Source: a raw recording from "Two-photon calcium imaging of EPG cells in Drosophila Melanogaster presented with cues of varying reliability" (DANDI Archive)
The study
The authors image EPG head-direction (compass) neurons in head-fixed Drosophila walking on an air-supported ball, with a visual stripe and/or wind as direction cues, to ask how cue reliability shapes the head-direction signal and how cues are combined and learned.

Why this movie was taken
It is one of many recordings across flies and cue blocks, not chosen for what it shows. Adult female, fly 45, 60D05/GCaMP7f; brighter means higher calcium, a proxy for activity. A bright stripe is the only cue, in closed loop (it moves with the fly's turns), after a block pairing stripe and wind. The protocerebral bridge runs across the frame; each half maps the full circle of directions. Top: fluorescence, mean of 12 planes. Bottom: rise above each pixel's 20th percentile, smoothed; leftover brain movement also shows there. 183 frames, 0 to 59.49 s, about 0.33 s apart, each averaging 3 volumes; motion-corrected, fixed contrast. Scale not recorded; view rotated, possibly mirrored. Ball heading (cumulative degrees, sampled every 1.5 s): 0 at 0 s, -138 by 3 s, -353 by 18 s (mostly after 16.5 s), -451 by 25.5 s, -442 at 36 s, -297 at 39 s, -346 at 40.5 s, -248 by 42 s; nearly constant between these turns and afterwards.

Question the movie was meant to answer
How is EPG activity distributed along the bridge over time, and does it change when the fly turns or stands still?

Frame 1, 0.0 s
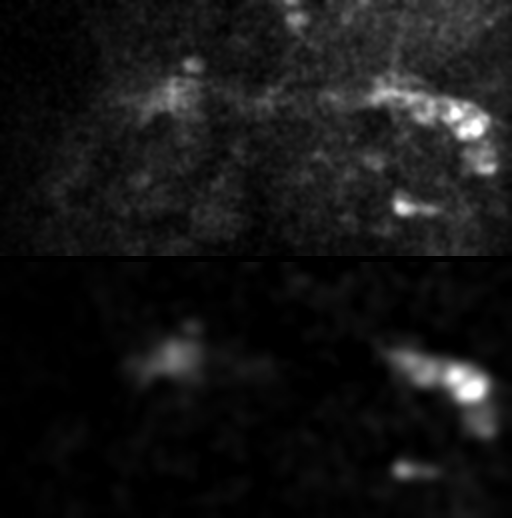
The EPG neurons are the fly's compass cells. Each has dendrites in one wedge of the ellipsoid body and sends an axon to one glomerulus of the protocerebral bridge, so the ring of directions is laid out twice, once along each half. In other work, recurrent excitation and broad inhibition, partly through Delta7 neurons in the bridge, hold activity to a single bump on the ring. P-EN neurons shift that bump when the fly turns, and visual ring neurons tie it to landmarks through plastic inhibitory synapses. Here the stripe is the only cue after a block with wind, so the recording tests how well the compass tracks heading with vision alone.

At the start, the EPG population already holds localized activity. GCaMP7f is brightest in a couple of adjacent glomeruli in the outer part of one half, with weaker calcium toward the midline and the lateral tip. The opposite half has a dimmer, broader patch, probably the matching copy of the bump, while the bridge near the midline is nearly silent. The imbalance between halves could reflect expression, or tissue tilt or depth, rather than activity. The bright spot with a short tail off the bridge may be an EPG neurite, but I can't identify it. One frame cannot show which heading this position encodes.

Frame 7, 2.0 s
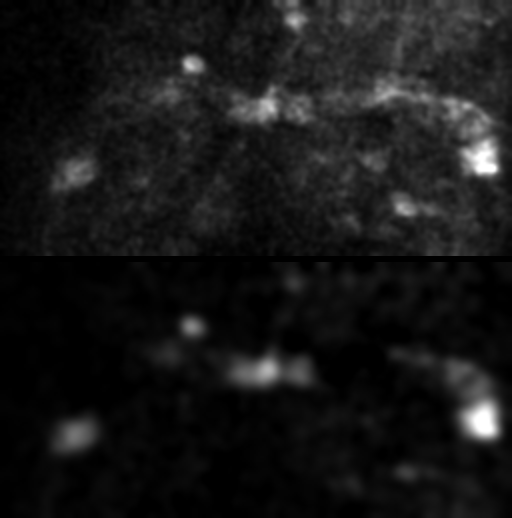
The compass bump is moving around the ring while the fly begins a turn that reaches 138 degrees by 3 s. In the stronger half, EPG calcium leaves its starting glomeruli for the lateral tip within about 0.7 s, partly returns near 1.3 s, then concentrates at the tip by 2.0 s. In the weaker half, activity shifts from mid-bridge toward the midline, slipping back at the same moment, so the earlier patch does look like the matching copy. Both copies travel the same way along the bridge, and by 2.0 s each is wrapping around: activity appears at the weaker half's lateral tip and just across the midline in the stronger half.

P-EN neurons probably push the bump, with the moving stripe helping. Heading samples are too sparse to say whether the brief reversal followed a counter-turn. The halves remain unequal as different glomeruli activate, which favours expression or optics as the cause.

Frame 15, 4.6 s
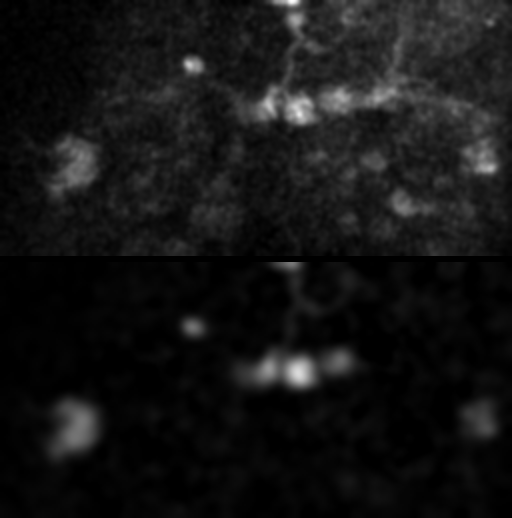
With the turn over, the compass bump has settled, and the EPG network holds it in place. Most of the shift is done by about 2.9 s: calcium fades at the stronger half's lateral tip and rises in its glomeruli nearest the midline, while the weaker half's tip brightens and its medial patch contracts toward the midline. The same glomeruli then stay active to 4.6 s while heading is nearly constant, so one bump straddles the ring's seam and shows up at both ends of each half. If eight glomeruli map the circle, the bump has moved about 135 degrees for a 138-degree turn, so the compass has kept pace. Recurrent excitation and a stationary stripe could both maintain it; this block cannot separate them.

The peak sits in a medial glomerulus of the stronger half, so that half still holds the brightest EPG axons, as a fixed left-right difference in expression or optics would predict. Its lateral tip is now dimmer than the weaker half's tip, but only because the bump has moved on from it. The peak is also dimmer than mid-turn, perhaps from less turn-related drive or because these glomeruli are dimmer. A thin process rising from the medial bridge brightens too, possibly the neurite of a newly active EPG cell.

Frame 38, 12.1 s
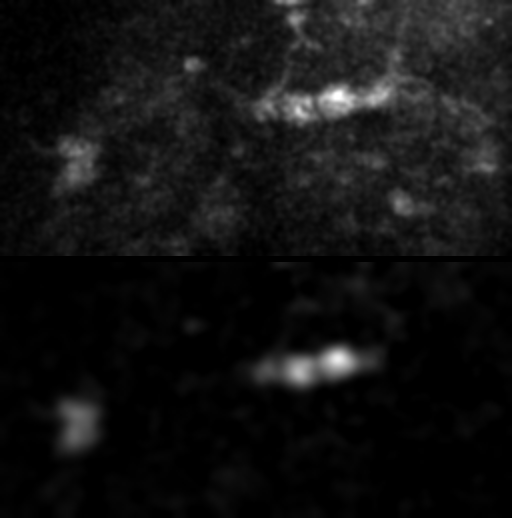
The compass bump is creeping while the fly hardly turns, so the network's hold is looser than I said at 4.6 s. In the stronger half, the EPG peak passes smoothly from a glomerulus near the midline to its outer neighbour, while that half's lateral tip and the glomeruli flanking the midline lose calcium. In the weaker half, the extreme lateral tip fades while the glomerulus just inside it stays active. Both copies therefore slide less than one glomerulus, about 25 to 30 degrees, onward in the direction of the first turn. The handover is mostly done by 8.5 s, much slower than the turn-driven movement, and one glomerulus more than doubles its calcium, so this is not simply indicator decay.

The bump already matched the turn when it stopped, so this creep carries it beyond the heading change. Visual ring-neuron input could be drawing it toward a learned alignment with the stripe that differs from the starting one. Ring drift, unequal P-EN drive or a turn missed between samples could also explain it, though the sampled heading barely changes.

The round spot above the weaker half fades as the glomeruli flanking the midline retreat, so it may belong to those EPG cells.

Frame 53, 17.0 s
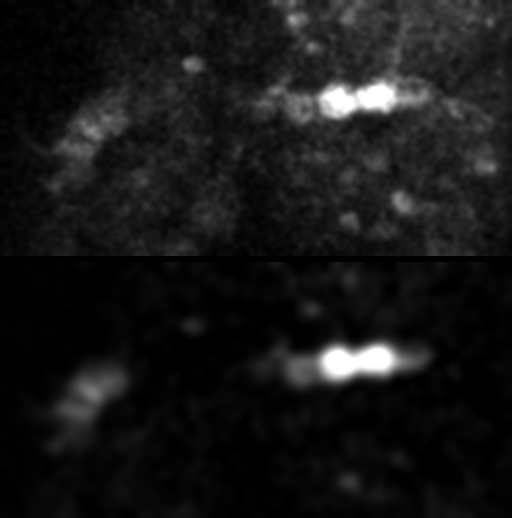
The compass bump holds, dims, then is rapidly relocated and boosted as the fly begins its next big turn. From 12.1 to 14.4 s, with heading nearly constant, the same EPG glomeruli stay active, so the creep has stopped. By 15.0 to 16.3 s their calcium falls, and the bump slips back by roughly half a glomerulus: toward the midline in the stronger half and outward at the weaker half's tip. Heading rises about 12 degrees by 15 s, so this slip fits a small counter-turn. By 17.0 s the bump has swung the other way, past its old position: the stronger half's peak sits about one and a half glomeruli farther from the midline than at 16.3 s, and the other copy moves inward from its tip.

This swing repeats the first turn's direction, and heading is again falling, from -153 degrees at 16.5 s to -353 by 18 s, so falling heading moves the bump one way along the bridge both times. P-EN neurons probably push it, with the moving stripe helping.

The surge fits stronger drive during turning; in other work EPG bump intensity rises with turning speed (PMC5440168). It appears mainly in the stronger half, whose bump is moving outward, while the weaker copy shifts with little gain, so turn-side drive as well as a fixed difference could set the imbalance here.

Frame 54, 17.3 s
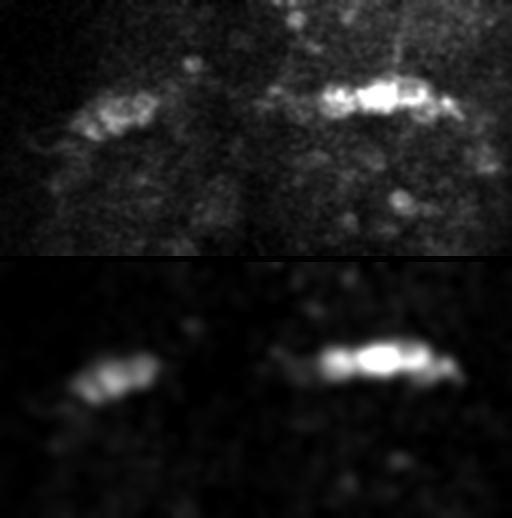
The compass bump keeps rotating quickly during the turn, in the same direction as its last jump, so that jump was not a momentary flicker. In the stronger half, the EPG peak moves about one glomerulus away from the midline in 0.33 s: the medial, trailing glomeruli lose calcium while two farther out gain it. In the weaker half, the matching copy advances from the tip toward the midline, and now brightens too, so turn-related drive appears to reach both copies.

The active stretch looks broader, probably because the bump moves while volumes are averaged and GCaMP7f decays slowly in the glomeruli left behind, rather than because the compass is less certain.

P-EN neurons probably push the bump, with the moving stripe possibly helping. The motion continues the first turn's direction, as expected while heading keeps falling. In other work too, the two copies sweep along the bridge in parallel, like windshield wipers, instead of mirroring each other (PMC5440168).

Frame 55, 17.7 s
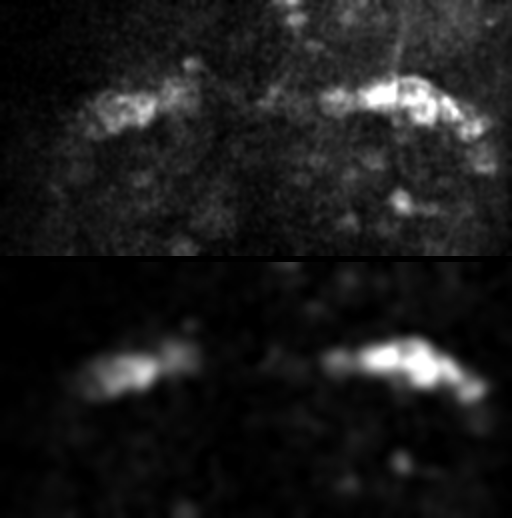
The compass bump keeps rotating through the turn, in the same direction for a third step and with no sign of slowing. In the stronger half, EPG calcium drops in the trailing medial glomerulus, the peak spreads into the next glomerulus outward, and the glomeruli toward the lateral tip switch on. In the weaker half, the matching copy fades on its tip side while nearly silent glomeruli closer to the midline become active. Both copies advance about one glomerulus in 0.33 s, roughly 45 degrees if eight glomeruli map the circle, so P-EN drive is probably sustained.

The leading glomeruli light up before the old peak has faded, which probably reflects volume averaging and slow GCaMP7f decay more than a wider bump.

Since 16.3 s the bump has moved roughly three glomeruli, about 145 degrees, the way it moves when heading falls. That fits a fast turn still in progress, since heading drops about 200 degrees between the samples at 16.5 and 18 s. Sparse samples cannot show whether the bump lags the fly from moment to moment.

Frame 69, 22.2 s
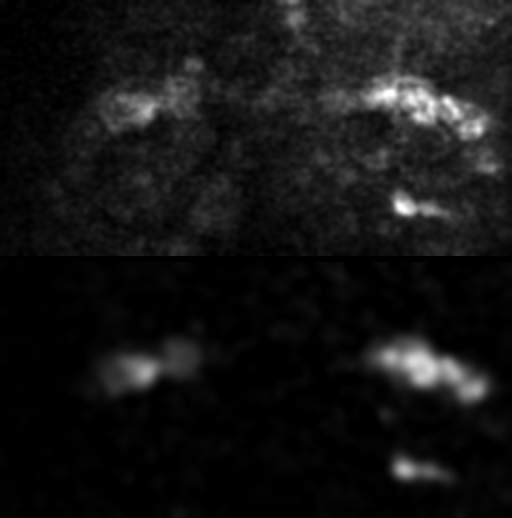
The compass bump stops rotating and is now held in place at declining activity. By 18.3 s, EPG calcium has largely left the stronger half's trailing medial glomeruli and built up in its outer glomeruli, while the weaker half's copy gains its leading medial glomerulus. From about 18.6 s the same glomeruli stay active as both copies dim, the stronger one by nearly half by 22.2 s. The leading edge fades slightly faster, but the bump's centre hardly moves. Less P-EN drive after the turn probably explains the dimming, while recurrent excitation and the stripe could hold the position. Bump strength has therefore changed without a change in the direction represented.

Heading is now within about 10 degrees of its starting value after a full turn, yet the bump sits roughly one glomerulus short of its starting place. The compass has returned close to its old alignment but not exactly, so either it under-rotated during the fast turn or its anchoring to the stripe is loose.

The isolated spot and its tail brighten again near the heading where they began bright, supporting a heading-tuned EPG neurite. Yet they rise as the bridge dims, so different kinetics or a shift in depth remain possible.

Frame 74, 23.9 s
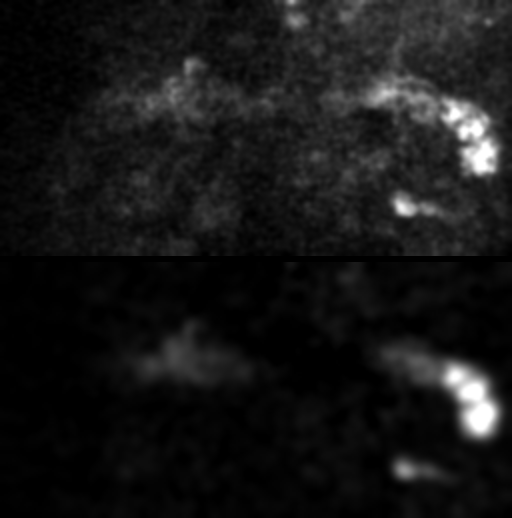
The compass bump leaves its hold and rotates again, in the same direction as in both earlier turns. The same EPG glomeruli stay active until about 22.9 s. By 23.2 s calcium begins shifting outward in the stronger half, then the mid-bridge glomeruli fade while the nearly silent lateral-tip glomerulus switches on at 23.5 s and shines strongly by 23.9 s. The weaker half's copy slides toward the midline but becomes dim and diffuse.

The bump moves about one and a half glomeruli, roughly 65 degrees, while the sampled heading falls only about 17 degrees by 24 s. This makes up the shortfall left after the last turn, so the compass is probably being pulled back into line with the stripe as P-EN drive starts it moving. A larger turn that partly reversed before the next sample could also explain the mismatch.

The surge again favours the stronger half, where the bump travels outward, as at 17.0 s. Side-biased P-EN drive, described in other work (PMC5440168), could explain that, though glomerulus-specific expression remains possible.

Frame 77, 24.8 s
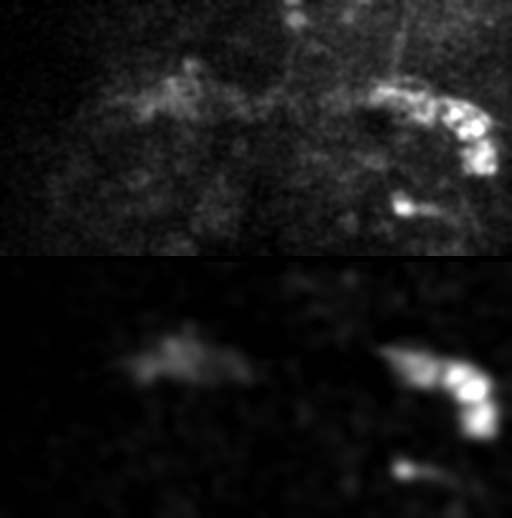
The compass bump stops advancing and slips partly back, by well under one glomerulus. Between 24.2 and 24.5 s, EPG calcium drops in the stronger half's lateral-tip glomerulus and rises in the mid-bridge glomeruli that had just faded, so the bump's balance shifts inward while the outer pair stays brightest. The faint weaker copy strengthens on its side away from the midline, the matching direction. By 24.8 s the pattern is nearly steady. Because trailing glomeruli gain calcium, the retreat is more than indicator decay at the tip.

The slip amounts to only about 10 degrees. The bump may have overshot and been pulled back by stripe input through ring neurons, or the fly may have made a small counter-turn between heading samples.

The same half stays much brighter although its bump now moves inward. That weakens my suggestion that side-biased P-EN drive sets the imbalance and leaves glomerulus-specific expression more plausible, though slow GCaMP7f decay could hide a quick change in drive.

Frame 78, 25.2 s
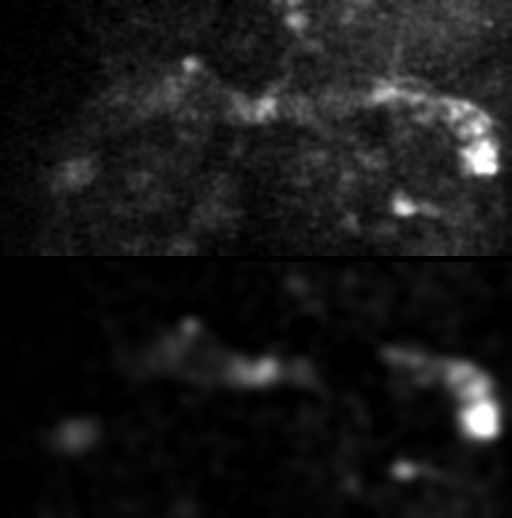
The compass bump resumes its rotation in the same direction as at 23.9 s, so the slip back was only a brief interruption. In the stronger half, the mid-bridge glomeruli and the outer pair lose calcium within 0.33 s, while the lateral-tip EPG axons brighten and become the clear peak. In the weaker half, the diffuse mid-bridge patch fades and activity appears beside the midline. Its lateral tip also lights up, with a faint rise across the midline, as the bump wraps over the ring's seam. The step is just over one glomerulus, about 55 degrees.

The pattern resembles that at 2.0 s, partway through the turn to -138 degrees. Heading reaches -451 by 25.5 s, equivalent to -91, so similar headings recruit similar glomeruli, as expected if the stripe anchors the compass. The roughly 40-degree offset of the previous hold is gone.

P-EN drive from a turn made in two bursts could explain the stop and restart, but the sparse heading samples cannot show it.

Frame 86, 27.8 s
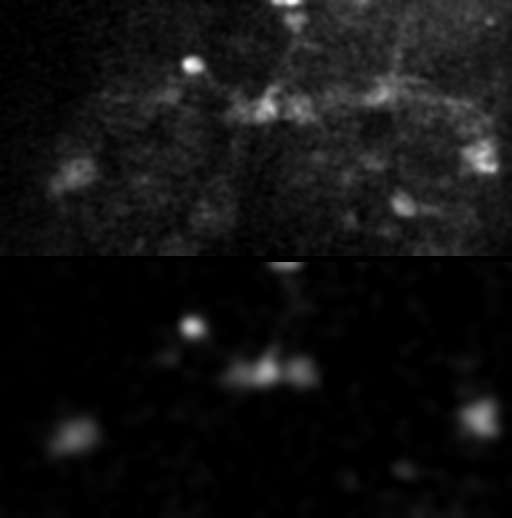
The compass bump completes its move and settles across the ring's seam, where the EPG network holds it while heading is nearly constant. In the stronger half, the trailing outer glomeruli lose most of their calcium by 26.1 s and are almost dark by 26.5 s. The lateral tip dims but stays active, while the weaker half's tip and the first glomerulus across the midline gain calcium by 25.5 s. The same four sites then persist to 27.8 s, so the bump has narrowed and holds its position as it dims. Slow GCaMP7f decay probably explains the lingering tail, and weaker P-EN drive after the turn the dimming.

A round spot above the weaker half and the process rising from the medial bridge brighten, while the tailed spot beside the stronger half fades. These opposite changes support heading-tuned EPG structures better than a general change in brightness. The spots could be cell bodies, with the tail a primary neurite, though small depth shifts remain possible.

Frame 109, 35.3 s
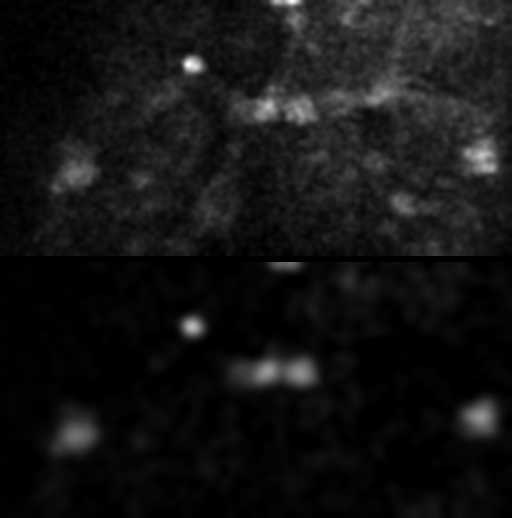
The EPG network holds the compass bump in place for another 7.5 s while the fly hardly turns, about 9 degrees in all. The same four sites stay active: both lateral tips and the glomeruli flanking the midline. GCaMP7f calcium would decay well within this time, so these neurons must still be firing, sustained by recurrent excitation, stripe input or both. The bump's centre slides only about 10 degrees, mostly by 29 s, so the larger creep after the first turn is not an inevitable property of this ring.

Activity sags until about 33 s, most clearly at the stronger half's tip, then partly recovers by 35.3 s without clearly moving to new glomeruli. Bump strength can thus vary separately from position, perhaps with arousal or small leg movements. The stronger half's medial glomerulus ends slightly ahead of its neighbour, but their balance fluctuates, so I would not call it drift.

These sites overlap those at 4.6 s, when heading was nearly 50 degrees farther round (-138 versus about -91), but the patterns are not the same. At 4.6 s the stronger half's lateral tip was weaker and activity reached one glomerulus farther from the midline. The bump centres differ by roughly 25 degrees in the expected direction, so the compass does separate these headings, if not by their full difference.

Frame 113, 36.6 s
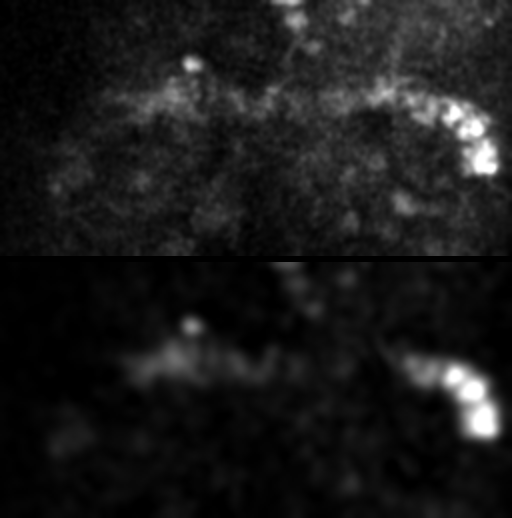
The compass bump steps one way, then swings rapidly back past its starting point as the fly begins its next turn. By 35.6 s, EPG calcium shifts about one glomerulus outward from the midline in the stronger half while its lateral tip dims, the direction linked to falling heading. It stays nearly there until 36.0 s. Then the stronger half's tip surges, and by 36.6 s its outer glomeruli are bright too, while the medial ones fade. In the weaker half the tip empties and a dim mid-bridge patch appears.

Both copies thus travel between two and three glomeruli in about 0.6 s, opposite to the large earlier turns. Those came with falling heading, and here heading rises 145 degrees between 36 and 39 s, so the bump reverses along the bridge when the fly turns the other way. P-EN input from the other side probably drives the swing. The first step may be a brief counter-turn missed by sampling.

The surge stays in the stronger half even though its bump now moves inward, so side-biased P-EN drive explains the imbalance poorly, and expression or optics fits better.

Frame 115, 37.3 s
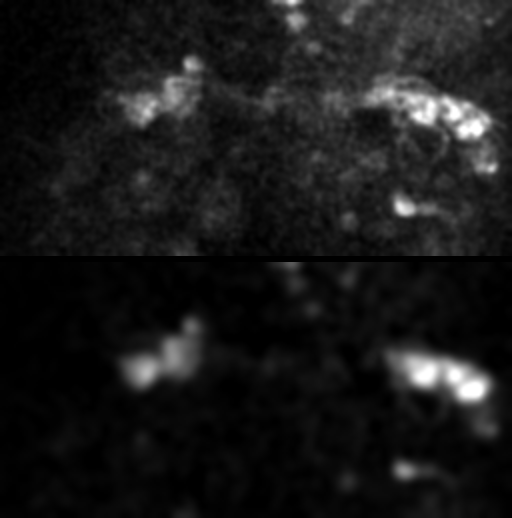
The compass bump advances about one more glomerulus in the direction of rising heading, then nearly stops. By 36.9 s, the stronger half's lateral-tip EPG axons lose most of their calcium while its mid-bridge glomerulus brightens. In the weaker half, activity leaves the midline side and builds in two glomeruli farther out. By 37.3 s the tip has dimmed a little more, but the peaks hardly move, so the turn probably pauses here or P-EN drive weakens.

The tip's steep fall within 0.33 s shows that GCaMP7f can report a rapid shutdown, so I leaned too heavily on slow indicator decay to explain lingering signals. Broad inhibition, perhaps through Delta7 neurons, probably helps silence the trailing cells.

The pattern again resembles the start, and this turn must pass a heading equivalent to 0 degrees on its way to −297, as stripe anchoring predicts. The tailed spot brightens again while the round spot above the weaker half dims, supporting heading-tuned EPG structures.

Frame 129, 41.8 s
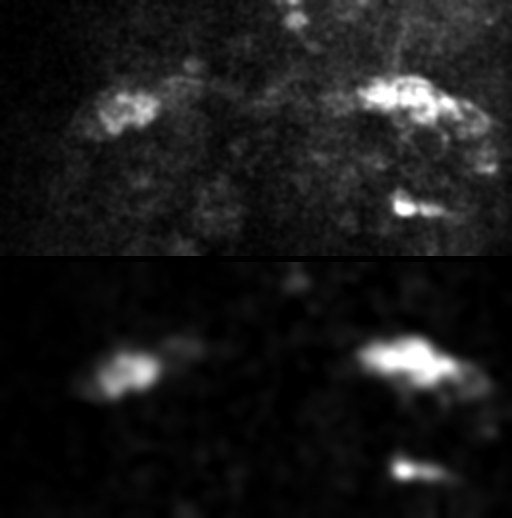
The compass bump tracks a zigzag turn, changing direction with the fly. It first swings outward in the stronger half, where the lateral tip lights up strongly at 38.2 to 38.6 s, about one glomerulus in the direction of falling heading. EPG activity then moves inward by about one and a half glomeruli by 39.2 s, as the outer glomeruli and tip dim. By 40.2 s the outer pair brightens again and stays ahead to 41.2 s. Then by 41.8 s the peak moves inward again by about one to one and a half glomeruli, while the weaker half's copy leaves its medial glomeruli and builds outward.

Heading rises to -297 by 39 s, falls 49 degrees by 40.5 s, then rises 98 by 42 s, matching the later steps in order and direction. The excursion at 38.2 s falls between samples, so it could be a brief counter-turn or a correction within the ring. P-EN input from either side probably alternates in pushing the bump. At about 40.5 to 41.2 s the pattern again resembles the start, near -346 (equivalent to +14), which supports stripe anchoring.

The weaker half clearly brightens in the last jump, consistent with turn-related drive, while the stronger half mainly shifts its calcium into the mid-bridge glomeruli. The tailed spot stays bright as the bump leaves the starting glomeruli, so its heading tuning is broader or less certain than I suggested.

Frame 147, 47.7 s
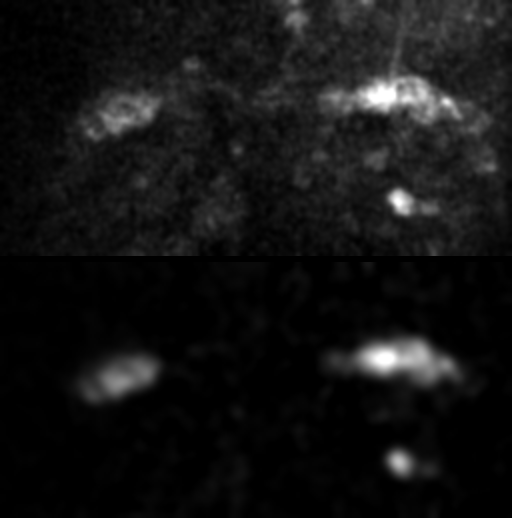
The compass bump weakens after the turn and creeps a little further in the direction of rising heading while the fly stays almost still. In the stronger half, the EPG glomeruli nearest the lateral tip lose calcium by about 43.8 s. The balance then passes gradually to the inner neighbour, which clearly leads by 47.7 s, when a faint glomerulus still closer to the midline is also brighter. The weaker copy dims, loses its medial shoulder and keeps its outer edge. Both copies thus shift about half a glomerulus, roughly 20 degrees, and the late gain in the leading glomerulus means this is not just GCaMP7f decay behind the bump.

The dimming fits falling turn-related drive. Measured against its alignment at the start, the bump stopped roughly 30 degrees short of the fly's turn, and the creep closes most of that gap. Stripe input may therefore be drawing forward a bump that lagged. The creep after the first turn also continued the turn's direction, but there it carried the bump beyond the heading change, so ring drift or a small unrecorded turn remains possible.

The tailed spot's tail fades much more than its round part, so they may belong to different cells, although a slight depth shift could also separate them.

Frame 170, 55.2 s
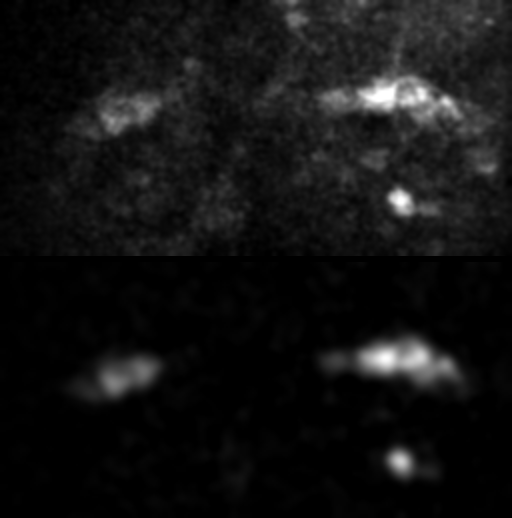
The EPG network holds the compass bump in place while the fly's heading is nearly constant, so the creep seen up to 47.7 s has stopped. The same mid-bridge and outer glomeruli stay active in the stronger half, as does the matching patch in the weaker half, and no new glomerulus joins. GCaMP7f calcium would fade well within 7.5 s, so the neurons must keep firing, probably through recurrent excitation, stripe input or both.

In the stronger half, the two brightest glomeruli trade small amounts of calcium: the inner one leads at 51.6 and 55.2 s and they are nearly equal in between. The weaker half's lateral edge dims slightly, but its copy does not clearly move inward, so I would not call this drift. The outer glomeruli that emptied after the turn do not refill, and the bump's centre stays within about 10 degrees. The earlier forward creep was therefore a lasting shift, larger than these fluctuations.

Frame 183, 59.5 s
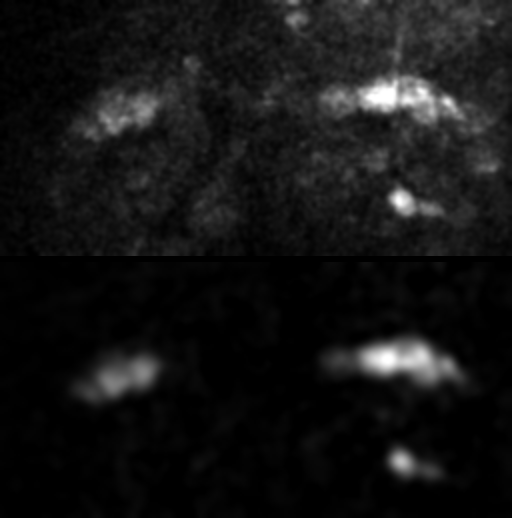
The EPG network keeps holding the compass bump to the end of the recording, while heading stays nearly constant. The same mid-bridge and outer glomeruli remain active in the stronger half, with the matching patch in the weaker half, and no glomerulus joins or drops out. The weaker half's lateral edge, which had dimmed by 55.2 s, is a little brighter again, so that change was a fluctuation and not drift.

The bump has now stayed within about one glomerulus for some 17 s since the last turn, at a fairly steady level in this final stretch. Ongoing firing must sustain it, but with the stripe visible and still, this block cannot separate visual input from recurrent excitation.

The tailed spot's tail rises and falls slightly while the bridge pattern stays put. Its brightness therefore does not depend on heading alone, which weakens my case for a heading-tuned neurite, although small depth shifts could cause the same flicker.

